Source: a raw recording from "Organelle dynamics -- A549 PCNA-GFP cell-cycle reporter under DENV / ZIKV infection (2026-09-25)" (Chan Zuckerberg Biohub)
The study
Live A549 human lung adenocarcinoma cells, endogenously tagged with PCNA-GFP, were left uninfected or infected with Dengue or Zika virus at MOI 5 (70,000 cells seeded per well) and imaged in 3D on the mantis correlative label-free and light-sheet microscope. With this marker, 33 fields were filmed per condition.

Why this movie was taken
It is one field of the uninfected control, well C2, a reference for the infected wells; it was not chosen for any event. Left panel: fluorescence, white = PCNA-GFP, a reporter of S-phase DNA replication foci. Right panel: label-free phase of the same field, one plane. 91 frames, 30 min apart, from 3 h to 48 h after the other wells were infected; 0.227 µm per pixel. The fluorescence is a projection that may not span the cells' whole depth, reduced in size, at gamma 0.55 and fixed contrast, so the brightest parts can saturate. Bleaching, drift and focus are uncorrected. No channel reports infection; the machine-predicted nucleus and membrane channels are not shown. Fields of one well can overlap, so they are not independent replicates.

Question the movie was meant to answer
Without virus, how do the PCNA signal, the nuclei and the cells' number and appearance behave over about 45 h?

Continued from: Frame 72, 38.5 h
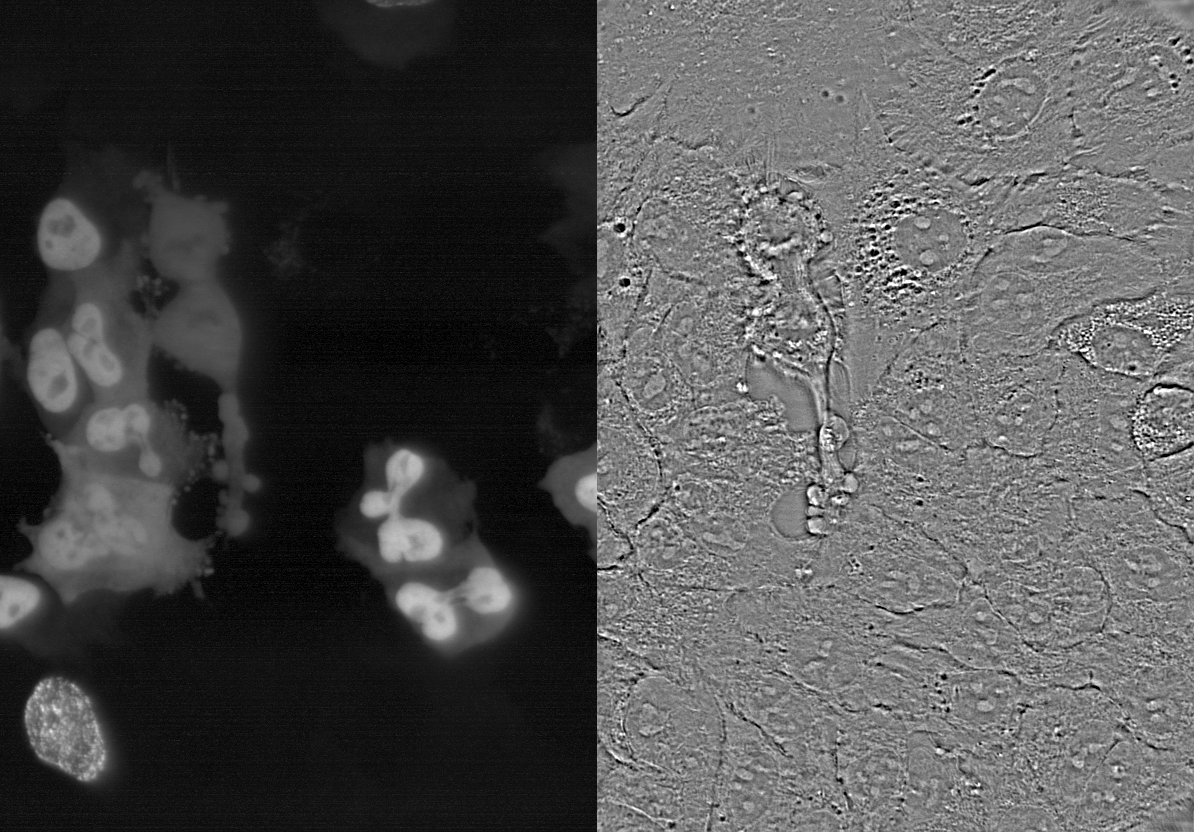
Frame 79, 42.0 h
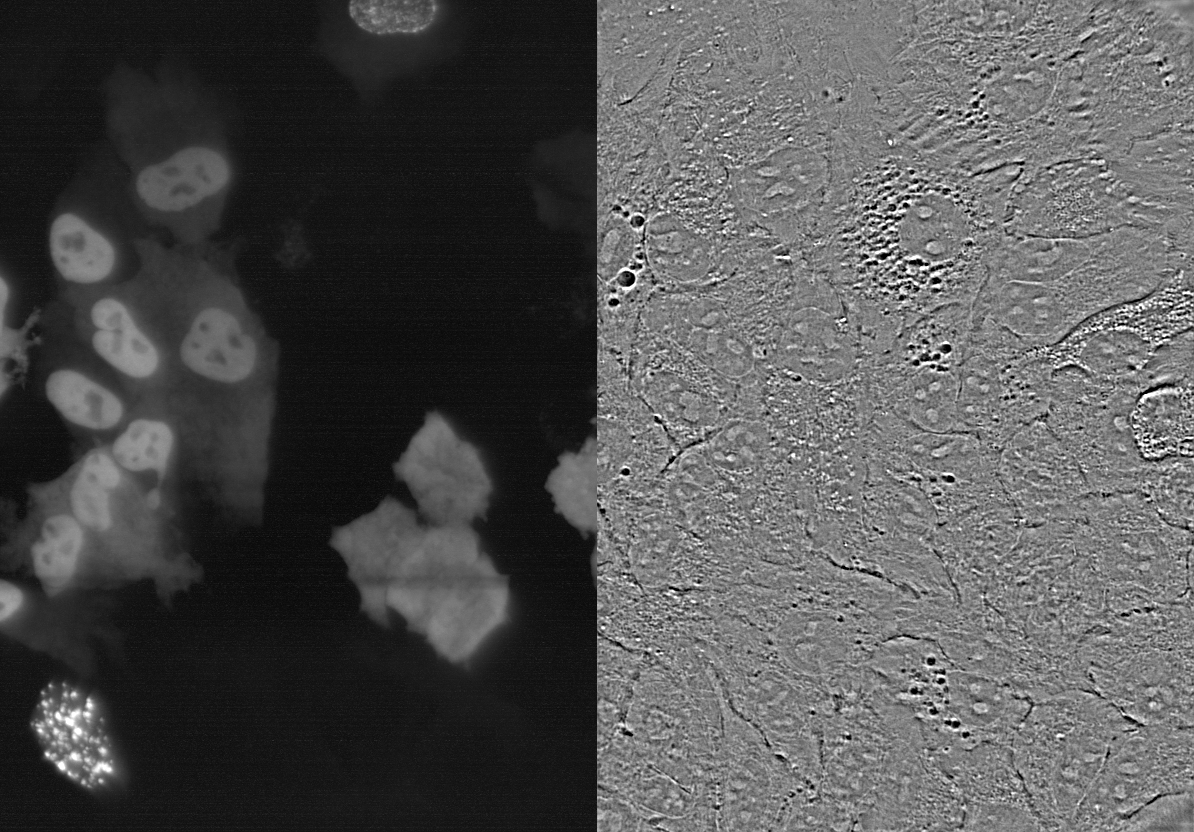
Both lobed sister cells enter mitosis and each divides, which confirms that they were separate cells. The upper cell disperses its PCNA by 39.5 h and the lower by 40.0 h, when both are round with a faint dark band, probably the metaphase plate. Their half-hour offset persists from S exit, with a G2 of about 2 h. By 40.5 h there are four bodies, two from each mother, and by 41.0 h they are flat and angular, yet PCNA remains diffuse at 42.0 h. Re-spreading has thus outpaced nuclear import, as after this lineage's previous division, suggesting a recurrent fault in nuclear reassembly or mitotic exit; completed separation is uncertain.

The elongated-nucleus cell divides cleanly: two daughters have nuclei by 39.0 h that enlarge in G1. The two-lobed cell's progeny import PCNA slowly into two nuclei, one for each body that left mitosis, though their borders overlap. Above them, the lobed nucleus compacts, but a small PCNA body persists on a stalk, possibly trapped chromatin. The lower-left nucleus reaches late S after 16 h, with large bright foci. A tagged nucleus already speckled when it came into view at the upper edge at 38.5 h is also still in S.

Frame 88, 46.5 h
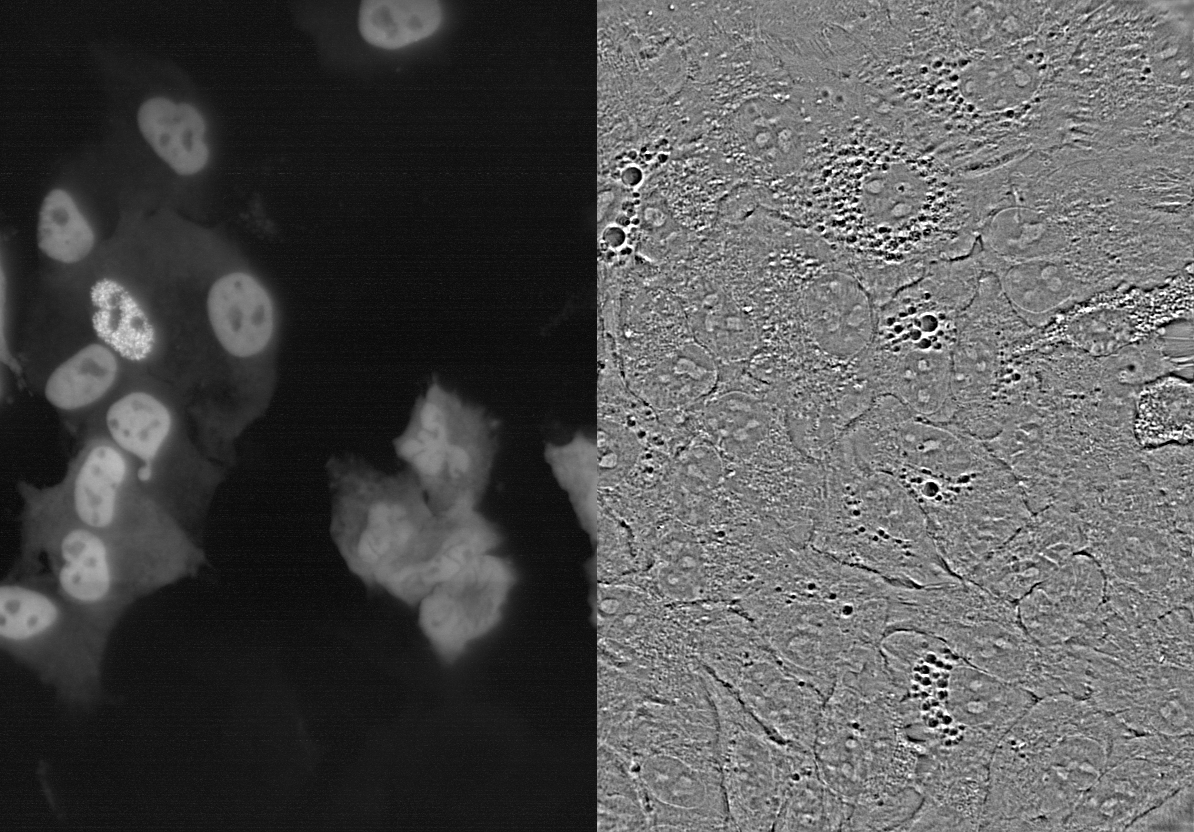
Replication starts in one nucleus and finishes in two, and one of these goes on into mitosis. Between the smooth neighbours, the notched nucleus, which is the dumbbell re-formed after the 36 h division, loads PCNA into fine foci by 44.0 h and brightens by 45.0 h. Its G1 lasted about 8 h, so a misshapen nucleus has again not blocked S entry. The lower-left nucleus loses its late foci by 43.0 h, after about 17 h of S. At 44.5 h its PCNA fills a contracting, spindle-shaped cell, as at earlier mitotic entries, giving a G2 of about 1.5 h. It is out of view by 45.0 h, probably rounding beyond the edge, so the outcome is unseen. The upper-edge nucleus that arrived in S at 38.5 h becomes smooth by 46.5 h, so its S phase lasted at least 7.5 h.

The lobed sisters' progeny finally concentrate PCNA in folded, irregular nuclei, faintly from 43.0 h and clearly by 46.5 h. Some nuclear import has therefore recovered, though much clamp remains cytoplasmic. The two-lobed cell's progeny now have two distinct nuclei. Their neighbour's stalked PCNA body persists, consistent with membrane-enclosed chromatin on a bridge.

Several PCNA-dark cells hold larger droplet-like vesicles, probably lipid storage, showing that this can occur without virus.

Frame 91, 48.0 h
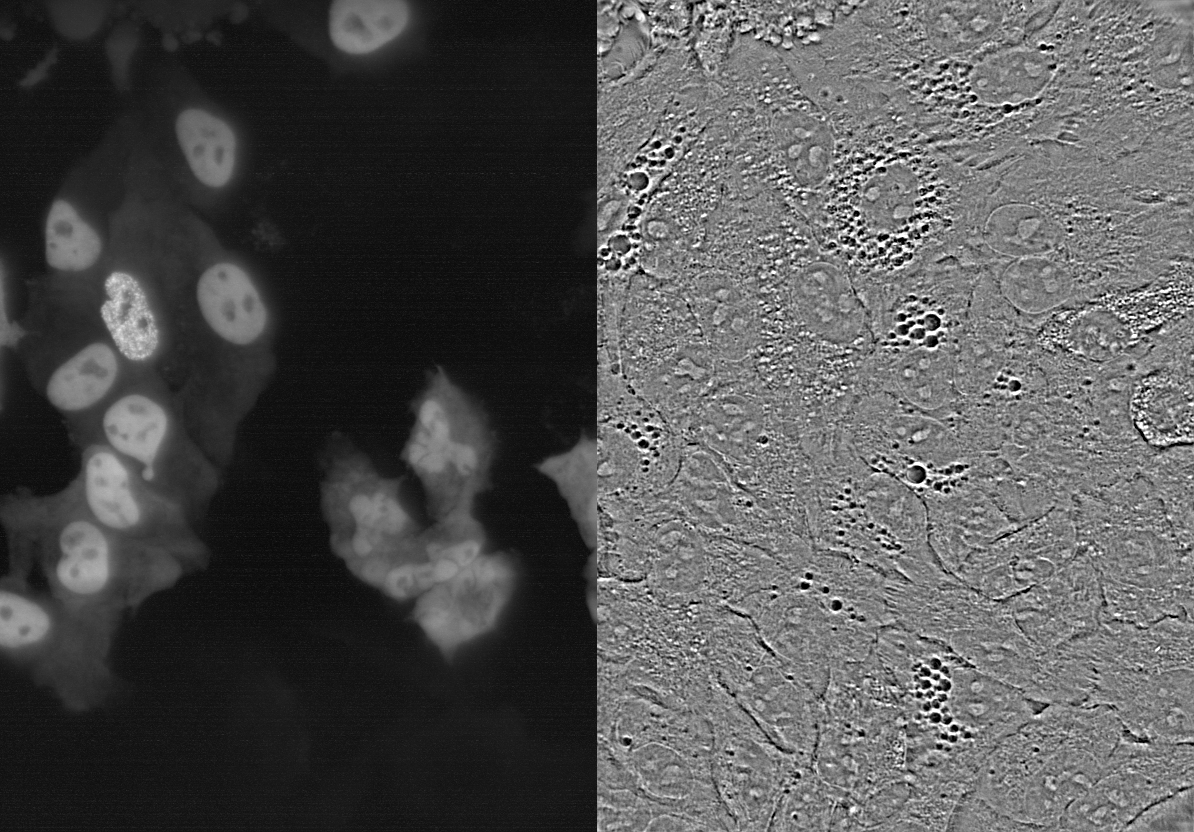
Nuclear import keeps recovering in the lobed sisters' progeny: about 8 h after metaphase, PCNA stands out more clearly in several compact, irregular lobes while the cytoplasm still holds much of it. A cleft opens between the left and upper bodies, so at least these two are partly separate cells; borders among the lower ones remain unclear.

The notched nucleus is still densely speckled 4 h into S phase, with no late-S foci. Both daughters of the 30 h division remain smooth 18 h after birth, so neither has started S; a prolonged G1 or quiescent state is likely. The upper-edge nucleus stays smooth, consistent with G2, and the stalked PCNA body has not been resorbed or cut free.

At the top edge, a tagged cell with diffuse PCNA enters view by 47.0 h and spreads further in by 47.5 h. By 48.0 h it has contracted into blebs and narrow arms. Earlier divisions looked similar, so mitosis is likely, but apoptosis cannot be excluded.

This control field ends as a crowded, droplet-containing layer, still replicating, with no proven death but recurrent nuclear defects.

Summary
PCNA clamps polymerases to DNA, so its pattern follows each A549 cell's cycle: smooth in G1 and G2, fine foci in early S, fewer large foci in late S, and cell-wide after nuclear envelope breakdown. The cells cycled out of step. At 3.0 h some tagged nuclei were replicating and others were smooth; divisions near 5, 12 and 13 h produced daughters that re-imported PCNA and entered G1. One daughter born at about 5 h was followed through a whole cycle of about 33 h (G1 14.5 h, S 13.5 h, G2 4 to 4.5 h). Two sisters born at 13.0 h began S at 18.5 and 19.5 h, finished by 33–34 h and entered mitosis at 35.5–36 h. Another nucleus replicated for about 16 h before dividing near 30 h. One lineage with lobed nuclei divided near 13 h and 40 h, each time rebuilding misshapen nuclei with slow PCNA import; both lobed sisters of the first division divided at the second. Cells with little PCNA signal also rounded and divided, so they were not simply out of cycle. Spreading and division closed the bare gaps by 34 h, and by 48.0 h one clearly speckled nucleus was still replicating in a crowded, vesicle-containing layer.

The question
Partly answered. Without virus, PCNA kept cycling: foci at 3.0, 10.5, 25.0, 36.5 and 48.0 h show continuing S phase, with S lasting roughly 13.5–17 h where both ends were seen. Visible G2 ran from about 0.5 to 4.5 h. G1 was the most variable phase: 5.5, 6.5, 8, 14 and 14.5 h in five nuclei, at least 18 h in both daughters of the 30 h division, and at least 20 h in one very large, probably polyploid nucleus. Clearly visible tagged nuclei rose from about six at 3.0 h to about ten, plus an irregular cluster, at 48.0 h, but migration in and out contributed. Most nuclei stayed oval with clear nucleoli; a few were lobed. No death was proven, although the blebbing cell at the last frame is unresolved. One field with many PCNA-dark cells cannot give population rates or show virus effects.

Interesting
1. Nuclear defects recurred within one lineage. Lobed nuclei returned after two divisions, and after the second much PCNA was still cytoplasmic about 8 h past metaphase. Yet lobed cells replicated and divided. Another uninfected field of this well also has lobed sister nuclei with slow import, so this is not unique to one field. Chromosome bridges, missegregation or faulty envelopes could cause this; light stress may contribute. The pattern is clear, the cause is not. Test with H2B, lamin and NLS reporters, and lower light dose.

2. Relatives kept similar timing while unrelated cells differed widely. Two sisters stayed about an hour apart at S entry and exit, and the lobed sisters about half an hour apart at S entry, S exit and mitosis, the latter close to the imaging interval. Sister phase lengths are correlated in other human cells [PMC6423720], and some A549 cells pause after mitosis through p21 [PMC11876327], so inherited state is plausible. I am moderately sure, as there are only two such pairs. Test by tracking many pairs with p21 and CDK2 reporters against unrelated neighbours.

3. Large droplet-like vesicles, present in one PCNA-dark cell at the start, became larger and commoner in several such cells from about 30 h to 48 h. Two other fields of this well show the same rise, although phase contrast also strengthens with time. Crowding or medium depletion may drive lipid storage. The rise is clear by eye, its size and lipid identity only probable. Test with BODIPY staining, varied density and fresh medium; it matters because flaviviruses also alter lipid droplets.

